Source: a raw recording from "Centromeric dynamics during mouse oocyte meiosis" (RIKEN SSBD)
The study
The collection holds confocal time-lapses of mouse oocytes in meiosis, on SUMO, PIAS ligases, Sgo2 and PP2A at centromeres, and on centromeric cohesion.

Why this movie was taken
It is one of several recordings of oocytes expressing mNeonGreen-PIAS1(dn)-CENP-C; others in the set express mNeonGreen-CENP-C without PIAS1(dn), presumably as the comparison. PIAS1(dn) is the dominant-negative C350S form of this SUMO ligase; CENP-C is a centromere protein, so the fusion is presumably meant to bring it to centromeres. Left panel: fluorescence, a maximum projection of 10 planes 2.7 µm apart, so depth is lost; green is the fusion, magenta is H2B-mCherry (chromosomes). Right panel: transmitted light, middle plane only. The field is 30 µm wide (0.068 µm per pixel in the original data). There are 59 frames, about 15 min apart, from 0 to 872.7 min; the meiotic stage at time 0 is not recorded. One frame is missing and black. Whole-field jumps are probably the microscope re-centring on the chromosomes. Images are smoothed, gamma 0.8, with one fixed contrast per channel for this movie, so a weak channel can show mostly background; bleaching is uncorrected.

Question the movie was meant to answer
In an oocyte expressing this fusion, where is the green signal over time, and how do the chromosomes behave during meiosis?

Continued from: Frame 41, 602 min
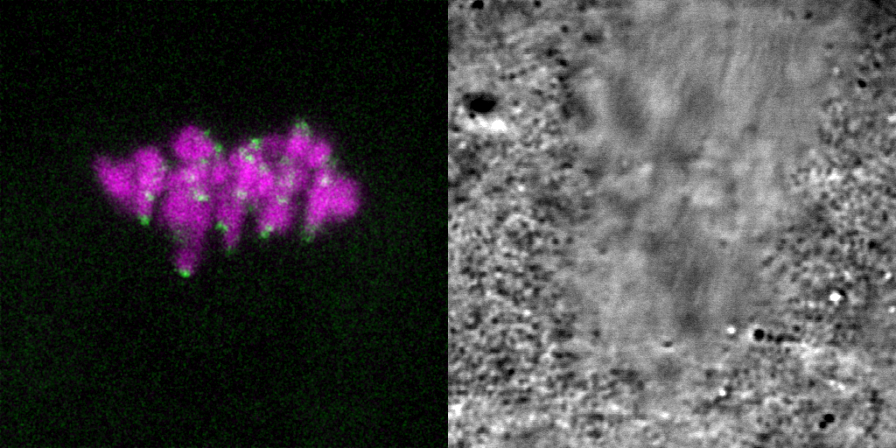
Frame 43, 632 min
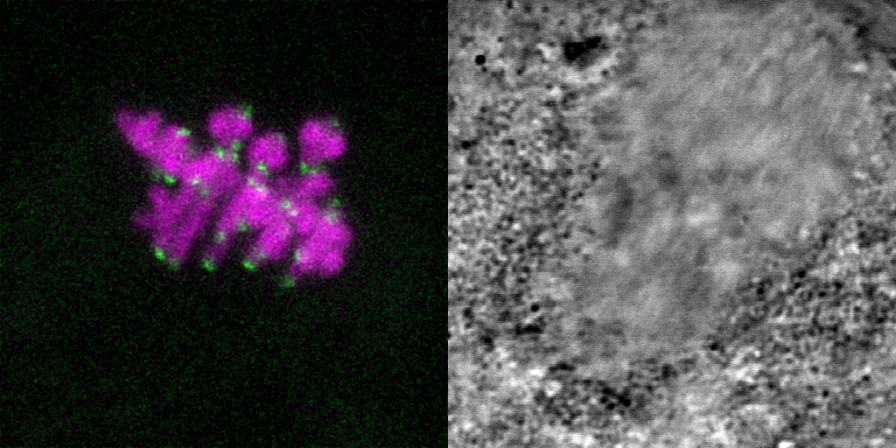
The oocyte's spindle is swinging in the plane of view while its homologues stay joined, about 9.75 h after envelope breakdown. The chromosome band, the rod-shaped bivalents and the striated granule-poor zone all turn the same way by roughly 20-30°, mostly by 617 min, so this is whole-spindle rotation.

The band seen at 602 min also loosens, from about 10 to 14 µm along the spindle axis. Three rounded bodies stand off toward one pole. At least two carry fusion foci on both their inner and outer sides, about 3.5 µm apart, so they are probably intact bivalents under two-sided pull rather than segregated homologues. They could be rim chromosomes shifted by out-of-plane tilt, or bivalents oscillating off the equator; the projection cannot decide.

On the opposite face, several rods keep foci at their poleward tips, and the earlier protruding chromosome, if tracking is right, now falls in line with them. With no two matched sets, this is not anaphase. The fusion stays mainly centromeric.

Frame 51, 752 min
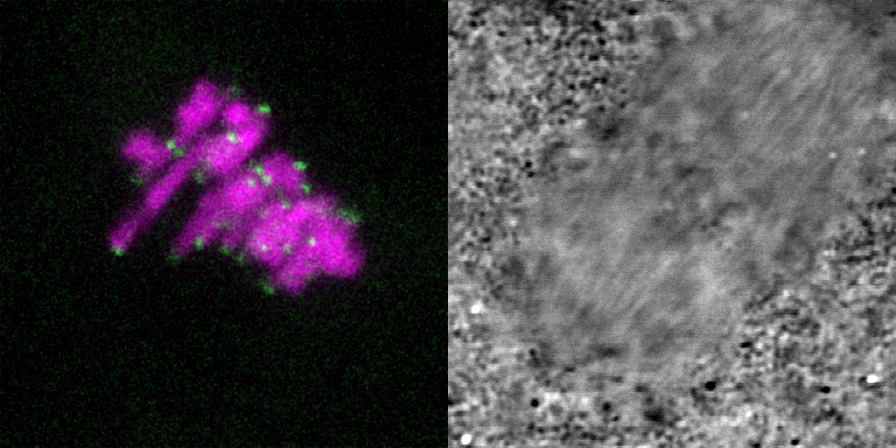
The oocyte re-forms its plate, then one chromosome is drawn out of it. By 677 min the array tightens from about 14 to 10 µm along the spindle axis. Two of the bodies that stood off at 632 min close up with it, which supports intact bivalents moving or tilting. The third still bulges from that face and stands off again at 692-722 min, then rejoins by 737 min; at 707 min it has fusion foci on two sides, so it is probably a bivalent making small excursions.

On the opposite face, one thin rod already protrudes about 4-5 µm at 662 min and from 692 min reaches toward a pole, about 7-8 µm long, with a fusion focus at its leading tip. It persists through 752 min, as a bivalent with one centromere pulled strongly poleward and its chiasma holding would do. A univalent cannot be excluded, because its inner end is buried among other chromosomes. By 752 min a narrow cleft separates the rod and a few neighbours from the main plate, so alignment is slipping locally.

The striated spindle stays bipolar, and no two matched sets part. Anaphase is still absent about 11.75 h after envelope breakdown, well after the other examined oocytes of this set parted their homologues with or without PIAS1(dn). Checkpoint signalling might hold it, but a regular effect of the fusion, still mainly centromeric, is unlikely to be the whole cause.

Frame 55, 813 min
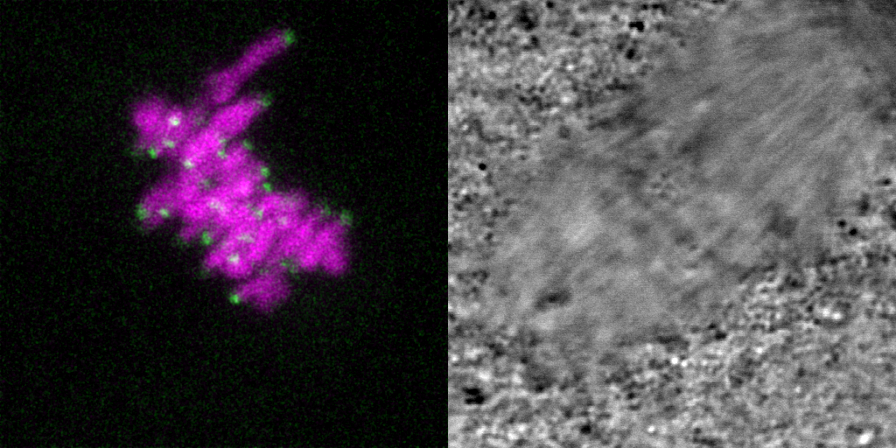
The oocyte briefly restores its plate, then a chromosome is drawn toward the opposite pole, still without anaphase about 13 h after envelope breakdown. The thin rod noted at 752 min persists through 782 min. There its H2B line runs on through the plate's end to a second fusion focus on the opposite face, about 12 µm from the first. One greatly stretched bivalent with its two centromeres pulled toward opposite poles would look like this, but a neighbouring chromosome, still separate at 767 min, may simply overlap the rod's inner end. By 797 min the rod is gone, the cleft has closed and the band is about 10.5 µm thick along the spindle axis. The rod was probably drawn in, since neighbouring rods keep their orientation and general tilting would not shorten it alone.

By 813 min a rod about 7 µm long extends from the same end of the plate toward the other pole, a fusion focus at its leading tip. It may be the same bivalent pulled by its other centromere, the neighbour, or a univalent; in other mouse oocytes univalents move back and forth along the spindle (PMC3898714). The 15-min gap prevents tracking. Alternating pull would imply unstable attachments. Whether so few could keep the checkpoint active is unsettled: oocytes can divide with rare misaligned bivalents (PMC3898714), yet one bivalent sustained the checkpoint in half-volume oocytes (PMC3220673). The striated spindle stays bipolar, and the fusion remains mainly centromeric.

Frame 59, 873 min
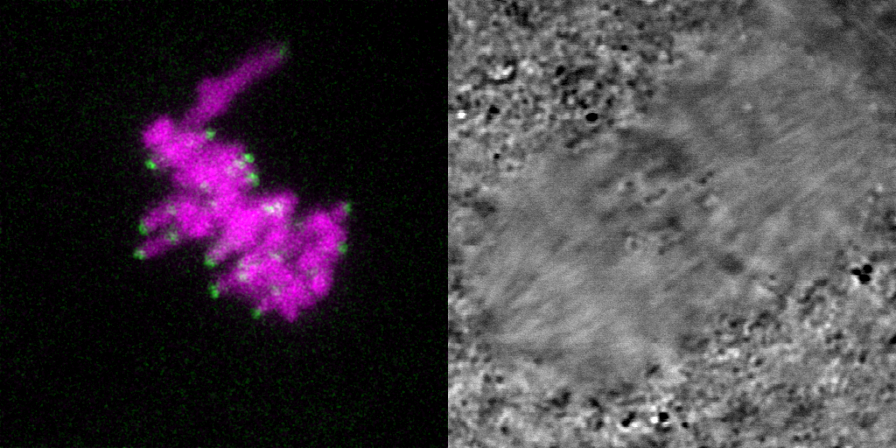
The oocyte ends the recording still in metaphase I, about 14 h after envelope breakdown, with one chromosome held under sustained pull. The rod seen at 813 min stays out for all five frames, its centromere toward the same pole, so this is a lasting displacement rather than a brief oscillation. From 828 min it shows a bulge behind its leading arm and, by 843 min, a thin H2B-labelled tail running back to the plate, about 8-9 µm in all. This favours a stretched bivalent over a univalent: the bulge is probably the chiasma region, the tail its partner homologue. Overlap with a plate chromosome remains possible. The fusion focus at its tip fades at 828 min, partly recovers at 843 min and fades again while others stay bright, perhaps from shifting between sampled planes.

At the plate's other end, bivalents part at 843-858 min and close up again by 873 min, so no segregation begins. The spindle stays bipolar. The fusion, centromeric to the end, did not block condensation, biorientation or alignment. Two other oocytes with the same fusion and two with CENP-C alone all parted their homologues within about 8 h of breakdown, so the apparent arrest is peculiar to this oocyte within that small group. Unstable attachment, imaging stress or an unusual response to the fusion could each explain it.

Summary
This mouse oocyte leaves prophase I and builds a metaphase I plate, but never segregates its homologues during the recording. At 0 min its nucleus and nucleolus are intact. The envelope breaks down between 30 and 45 min, and H2B-labelled chromatin condenses into bivalents. The fusion, apparently kept out of the nucleus until then, marks centromeres; its additional chromosome-wide coat, strong at 75 min, has mostly gone by 181 min.

From 166 to 226 min the bivalents lie in a ring about 22 µm across, centromeres mostly inward, probably around an unlabelled microtubule ball. Paired end foci from 241 min suggest opposing kinetochore pull, and the array narrows to about 12 µm by 331 min. It then looks spread until about 572 min, probably partly because the spindle tilted toward the viewer. A metaphase-like band appears at 602 min, about 9.25 h after breakdown. It loosens and re-forms, and single chromosomes are drawn out, one from about 662-692 min and one by 813 min. At 873 min, about 14 h after breakdown, the spindle is still bipolar, without anaphase.

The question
The movie partly answers the question. It shows the fusion's location fairly clearly: nucleus darker than cytoplasm and no centromeric foci at 0 min, foci at 45 min, foci plus a chromosome coat at 75 min, then mainly centromeric signal through 873 min (for example 211, 301 and 572 min).

The chromosomes condense, individualise, probably biorient and align (602 and 677 min), but alignment later slips (752, 813 and 873 min) and homologues do not segregate. The fusion therefore does not block alignment. Nor does it usually block anaphase I: two other oocytes of the set with this fusion parted their homologues about 6 h after breakdown, and two with CENP-C alone by about 6 and under 8 h. This oocyte is the exception among those five. Meiosis II, and hence sister-centromere protection, was not reached here. In the two other fusion oocytes chromosomes later lie scattered away from the main group, as might follow loss of centromeric cohesion, but their identity as single chromatids is not shown.

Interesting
1. The fusion coats chromosome arms at 75 min, then leaves. From 105 to 181 min the coat falls to less than half while the foci hold their brightness above their surroundings, so I am fairly sure the loss is selective then; before 105 min saturated foci leave it uncertain. CENP-C alone coats and leaves chromosomes too, so excess CENP-C may explain it. What does seem specific to the fusion is its absence from prophase nuclei, where CENP-C alone already forms foci. PIAS1(dn) alone at matched expression would test both.

2. A chromosome stays drawn toward one pole from 813 to 873 min, with a thin H2B-labelled tail reaching the plate from 843 min, after a rod at 782 min seemed to span the plate between two foci about 12 µm apart. This may be a bivalent under unbalanced pull, its chiasma holding. I am sure of the displacement, moderately sure of the bivalent. Finer z-sections, cold-stable microtubule staining and chromosome-specific FISH would separate this from a univalent or overlap.

3. No anaphase occurs by about 14 h after breakdown, despite a plate by 602 min. Checkpoint signalling, failed cyclin B1 or securin destruction, or imaging stress could explain it. The absence is certain, the cause unknown, and a regular effect of the fusion unlikely. Test MAD2 staining, securin reporters and MPS1 inhibition, and count how often such arrest occurs with and without PIAS1(dn).

